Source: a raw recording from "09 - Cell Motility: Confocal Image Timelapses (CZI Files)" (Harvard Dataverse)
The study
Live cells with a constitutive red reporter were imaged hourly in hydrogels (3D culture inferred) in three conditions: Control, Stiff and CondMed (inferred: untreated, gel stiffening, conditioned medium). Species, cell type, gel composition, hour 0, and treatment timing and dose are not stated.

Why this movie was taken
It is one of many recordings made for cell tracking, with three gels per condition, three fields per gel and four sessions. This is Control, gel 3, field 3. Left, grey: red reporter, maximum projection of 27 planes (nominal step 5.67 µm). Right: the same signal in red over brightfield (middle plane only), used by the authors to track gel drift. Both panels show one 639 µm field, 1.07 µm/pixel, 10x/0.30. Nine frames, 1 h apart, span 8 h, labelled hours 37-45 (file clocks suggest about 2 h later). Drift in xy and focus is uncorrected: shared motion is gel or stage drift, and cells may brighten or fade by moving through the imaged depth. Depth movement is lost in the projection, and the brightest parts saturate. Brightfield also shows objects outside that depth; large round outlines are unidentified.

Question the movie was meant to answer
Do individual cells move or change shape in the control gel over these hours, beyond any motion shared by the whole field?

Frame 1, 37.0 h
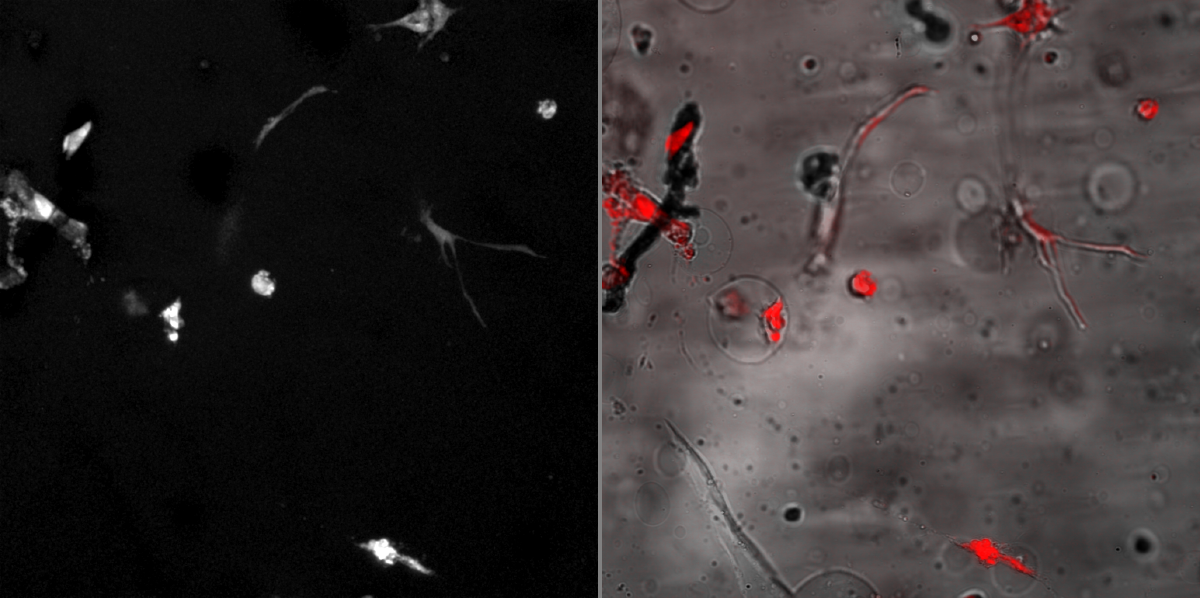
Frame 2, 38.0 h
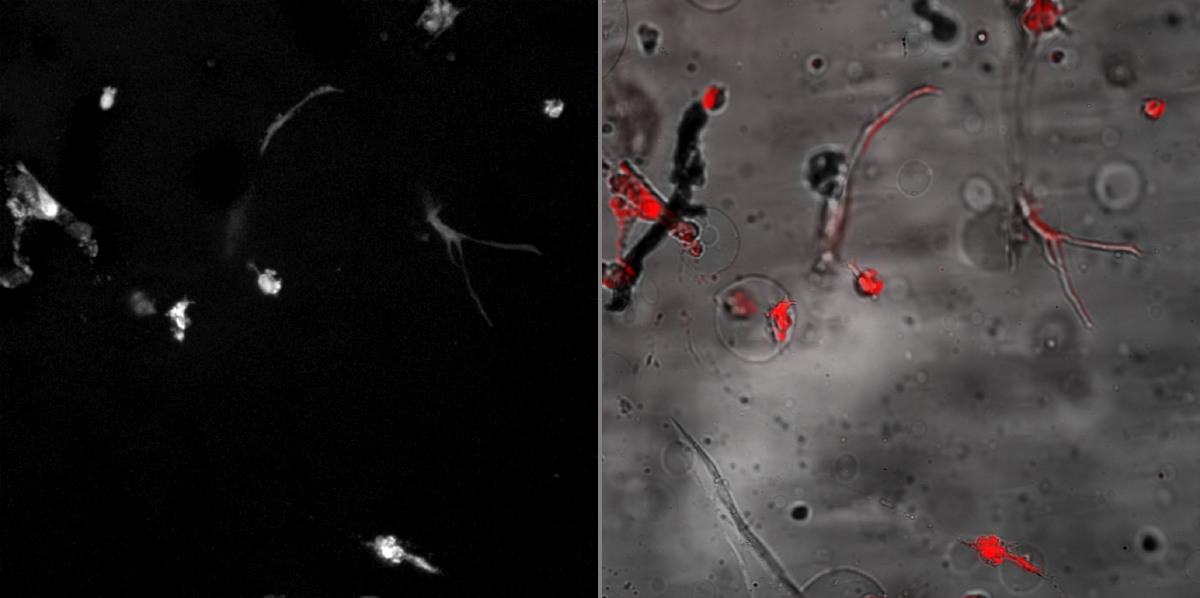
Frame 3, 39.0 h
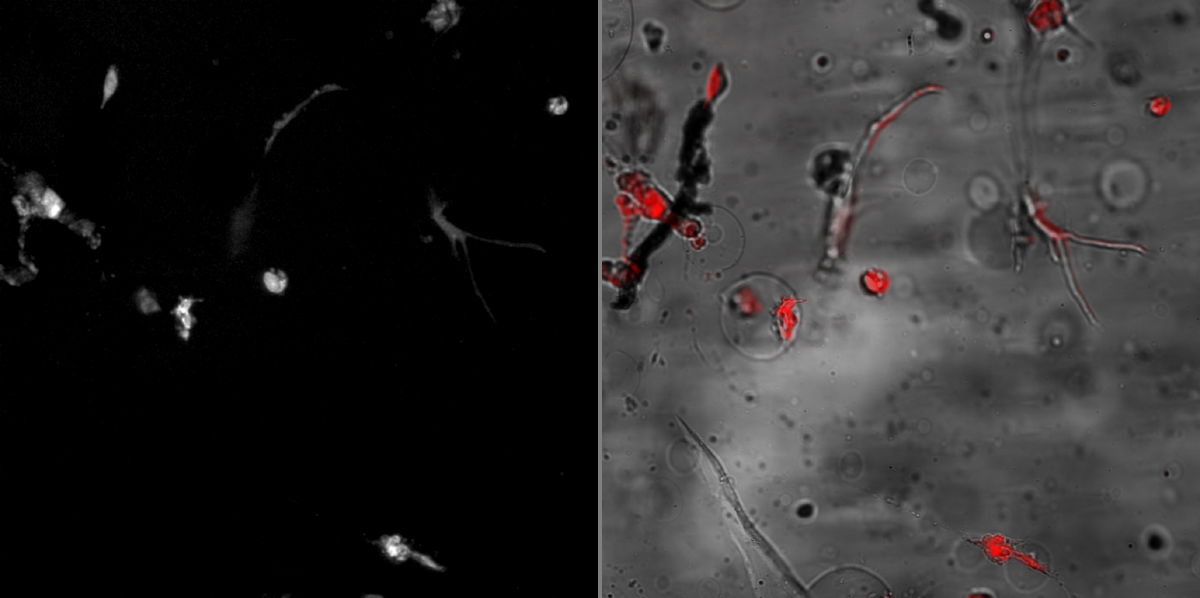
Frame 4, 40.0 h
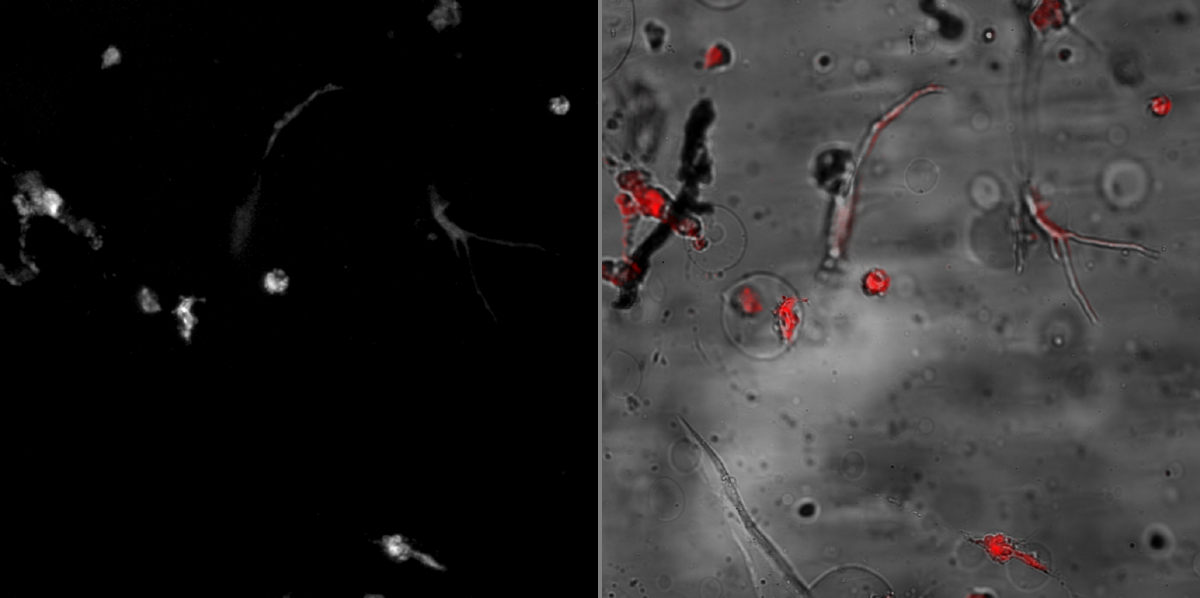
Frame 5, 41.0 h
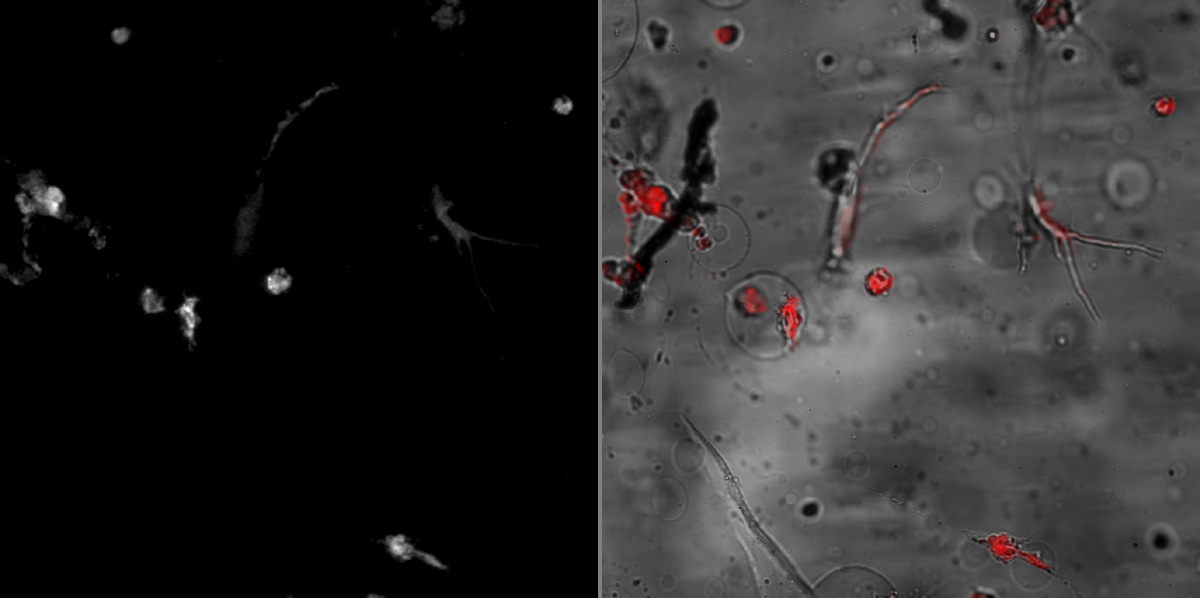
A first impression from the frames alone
A cell leaves its visible support, keeps its heading through an extension-contraction cycle, then stops within an hour. Seen: the cell runs along the structure (37-38 h), elongates past its tip (39 h), becomes compact (40 h), advances again (41 h) and shifts only about 9 µm at 42 h. No other visible cell travels comparably. Established: in one hydrogel with internal interfaces, interfaces guide rapid migration (PMC10980809, cited in the notes). Inference: a hidden gap or soft path continues the line of the structure and ends near 42 h. Persistent polarity that then collapses would look the same. Identity across the 37-38 h step is inferred.

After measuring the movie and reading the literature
A travelling cell passes a strand's tip, then stops
One cell in a gel carries on about 65 micrometres beyond the tip of a dark strand in three hours and then nearly stops sideways movement; why it stops cannot be told from this movie, and its simultaneous fading may only mean that it left the imaged depth.

The tests that would decide the cause (raw z-stack, labelled matrix, faster frames, a viability marker) could not be run, so the cause of the stop is open.

What is seen is one cell. At 37 h it overlies the upper arm of a dark structure; at 38 h a cell is at the tip; at 39 h it is stretched beyond it; at 40 h it is compact; at 41 h it has advanced again; then it barely moves. After drift correction the steps are 49, 13, 29, 24, 9, 5, 6 and 3 um per hour, and the brightfield body confirms the slowing. From 38 to 41 h it covers about 64 um within about 10 degrees of the structure's axis. The 42 h step is a turn of about 110 degrees. Local residual drift is about 1 um, so drift does not produce this. The projection could produce two parts of the story: contact with the structure may be mere overlap, and a stop may be a turn into depth. The 37-38 h identity is inferred.

The first reader's hidden soft path has no visible sign and no test here. Debris beside the route moved about 1 um or less, but its depth is unknown.

I had preferred a change in the cell's state, because its red falls to 7% of the start while the median of nine other regions ends at 103%. The recheck weakens this. Those nine range from 0.30 to 6.84, and two ends of one arched cell change in opposite directions, as focus drift would give. In a CondMed field, a cell that is sharp in brightfield throughout has almost no red at first and saturates later. Sharp brightfield therefore does not prove that a cell is inside the red imaged depth, and the fade is more likely movement out of that depth than reporter loss.

No other track in this field, and none of about 43 in five other movies, shows a comparable run, with one dim 31 um jump unchecked. This says little about frequency, because cells sitting on structures were not counted.

The record reports no such event and no paper was found. The nearest opened work is PMC10729874, where cells keep speed after leaving confinement. Interface-guided runs of similar speed (PMC10980809) and directional runs with contraction in plain gels (PMC3857815) are also known. I commit to an ordinary persistent run with a pause of unknown cause, about 60%. The raw z-stack of this cell and the arched neighbour is the next step: it separates depth from true arrest.

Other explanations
1. Turn into depth, so projected motion stops: about 20%. For: the fade, growing red-to-body offset (about 4 to 6-7 um), brightfield gradient 25 to 17. Against: static debris also loses sharpness (17.3 to 12.1); gel-wide focus drift would give the fade without any turn.
2. Hidden gap or soft path ending near 42 h (first reader): about 10%. For: run within about 10 degrees of the structure axis. Against: nothing visible along the route in brightfield. The needed test, labelled matrix or reuse of the path, cannot be run; debris dot A moved about 1 um or less around the passage, but its depth is unknown, so this is weak.
3. Cell-state change or dying cell causing arrest: about 10%. For: knobbly margins at 42-43 h, fade. Against: the fade is explained by depth; shape still changes to 45 h; no viability marker. Two other bodies lost red while visible, but depth is not excluded there either.
4. Two cells at 37 and 38 h: about 10%, overlapping the others; removes only the on-structure step.
5. Shared xy drift: below 2%. Bleaching alone: below 5%, as the median region recovers to 1.03.

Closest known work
Nearest: PMC10729874 (opened, passages). Breast cancer cells leaving confined collagen microtracks keep their attained speed in the wider region. Same: motion continues after a guiding geometry ends. Differs: still inside a fabricated track, known cells, many cells.
PMC10980809 (opened, passages): interfaces in bicontinuous gels guide migration; fitted speed 38.47 um/h along the primary axis, persistence 0.56 h. Same: guided runs at speeds of this order. Differs: designed interfaces; no run beyond a structure's tip in the passages read.
PMC3857815 (opened, passages): directional migration with body contraction and forward extension in PEG gels, no channels. Same: the shape cycle and directional runs. Differs: known cells, 15 min frames.
PMC9110550, PMC12716403: abstracts only, leads. 
Left as new: only this single instance, of uncertain contact and identity.

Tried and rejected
Withdrawn after the recheck: that the fade shows a change inside the cell, and that leaving the stack is unlikely. The control in checks and the mixed intensity changes in a check speak against both. Reference cells in a check were too selective; a check replaces them. Reference seeds in a check had swapped coordinates and are discarded except the mover. First debris script failed; in its repeat 'tip', 'far3' and the last B frame mis-locked and are not used. The 38 h brightfield centroid is merged with the structure. Automatic jumps in CondMed_Gel2_Image2 and shared shifts in Stiff_Gel3_Image2 are not counted as runs. Raw z-stack, viability, labelled matrix and faster imaging were not available.

